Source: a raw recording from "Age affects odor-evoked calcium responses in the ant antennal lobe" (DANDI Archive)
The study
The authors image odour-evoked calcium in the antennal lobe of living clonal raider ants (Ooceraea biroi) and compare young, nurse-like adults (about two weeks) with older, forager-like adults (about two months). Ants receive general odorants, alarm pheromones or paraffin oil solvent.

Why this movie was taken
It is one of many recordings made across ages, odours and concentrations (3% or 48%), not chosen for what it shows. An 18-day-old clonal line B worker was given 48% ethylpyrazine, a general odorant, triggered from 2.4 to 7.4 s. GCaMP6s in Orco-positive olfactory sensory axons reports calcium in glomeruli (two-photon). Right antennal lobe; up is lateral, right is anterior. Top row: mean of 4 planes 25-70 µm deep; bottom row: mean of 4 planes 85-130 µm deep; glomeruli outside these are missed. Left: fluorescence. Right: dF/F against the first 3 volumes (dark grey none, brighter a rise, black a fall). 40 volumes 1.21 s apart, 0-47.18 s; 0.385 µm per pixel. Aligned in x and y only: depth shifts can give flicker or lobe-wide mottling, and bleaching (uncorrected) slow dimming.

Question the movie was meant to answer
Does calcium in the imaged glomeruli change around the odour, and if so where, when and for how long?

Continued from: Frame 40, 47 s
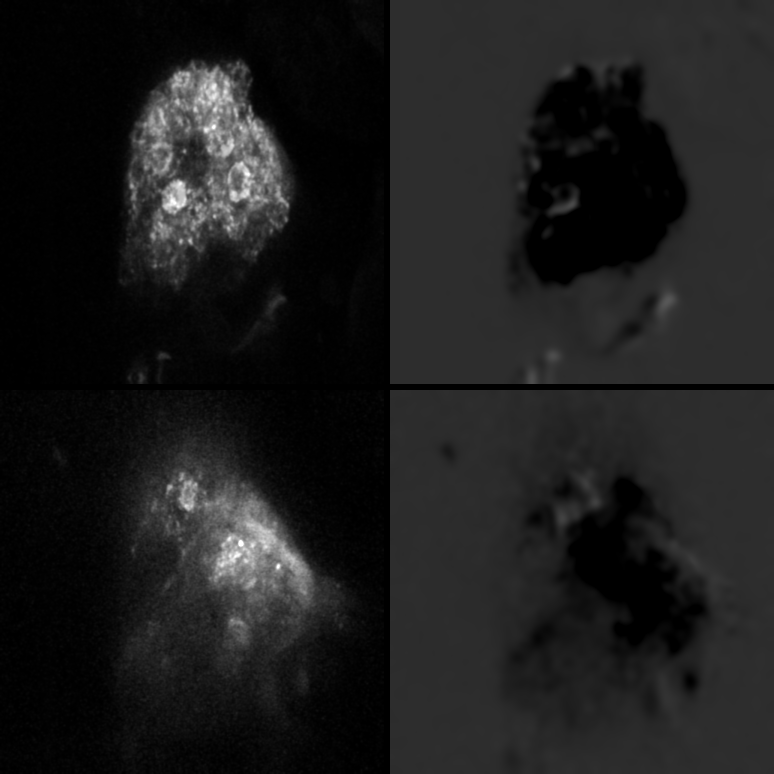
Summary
Orco-positive sensory neurons carry odour information from the antenna to the antennal lobe, where their axon terminals form glomeruli. In insects generally, odour-evoked spikes bring calcium into selected terminals, which GCaMP6s would report as local brightening. Here the terminals started at rest, with no clear response by 4 s. From about 5 s, during ethylpyrazine delivery, the deep posterolateral group rose weakly; the anterior margin followed about a second later, and by 8 s a small medial glomerulus and a ringed glomerulus beside the posterolateral group were also raised. A small shallow anterior patch stood out from its dimming surroundings from 6-8 s. The lobe lurched at 10-11 s and partly recovered by 12 s. The ringed glomerulus climbed through this to nearly 50% above baseline at 12-13 s, then sank smoothly, to half by about 24 s and to baseline by about 32 s. The small medial glomerulus instead flickered with a labelled strand beside it, and the anterior patches faded unevenly. Shallow terminals lost signal first medially, then almost everywhere. Depth shifts probably caused the flicker and part of the rises, with bleaching adding to the slow loss.

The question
Probably yes, but weakly and with movement mixed in. The best-supported change is in the deep ringed glomerulus beside the posterolateral group: it rises from about 8 s, peaks at 12-13 s and is back at baseline by about 32 s. Its signal hardly changed during the lurch and did not flicker with its neighbours. At 8.5 and 13 s the medial process closely resembled its shape at 2.4 s, yet this glomerulus was far brighter. The posterolateral group (from about 5 s), the anterior margin (from about 6 s) and the small medial glomerulus (from about 8 s) also rose, but flicker or plateau without a clean decay. The shallow anterior patch is a further candidate: another worker given the same odour shows a stronger rise in a similar place from about 7 s, also long-lasting. Here the lurch brightened that patch, so it is sensitive to position. Slow decay does not exclude calcium; a worker given isopropanol stayed bright for more than 15 s after delivery. Exact duration is uncertain because bleaching hastens the apparent fall. The shallow slab's deepening loss does not demonstrate inhibition. Without a solvent trial, odour specificity is unresolved.

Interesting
1. The medial process alternates between recurring shapes, and the small medial glomerulus flickers in step with the labelled strand beside it, so muscle or gut movement may displace the brain. I am fairly confident of displacement, unsure of its source. Filming the head while imaging a calcium-insensitive marker would test this, and solvent trials would show whether odour triggers it.

2. Several glomeruli have bright rims and dimmer cores, most clearly the anterior shallow one. Sensory axons may end mainly in an outer layer, as stained receptor axons do in honeybee glomeruli [PMC4148592], leaving the core to other neurons. The rims are clear; this layering is moderately likely. High-resolution stacks with labelled projection neurons and local interneurons could test it.

3. The ringed glomerulus peaked about 5 s after delivery ended and took roughly 10 s more to halve. Odour lingering at the antenna or prolonged firing of its sensory neurons could do this; in Drosophila some sensory axons stay active after odour offset [PMC5960692]. A depth offset could contribute, so confidence is moderate. Measuring odour at the antenna, with repeated trials and a reference fluorophore, would separate these.

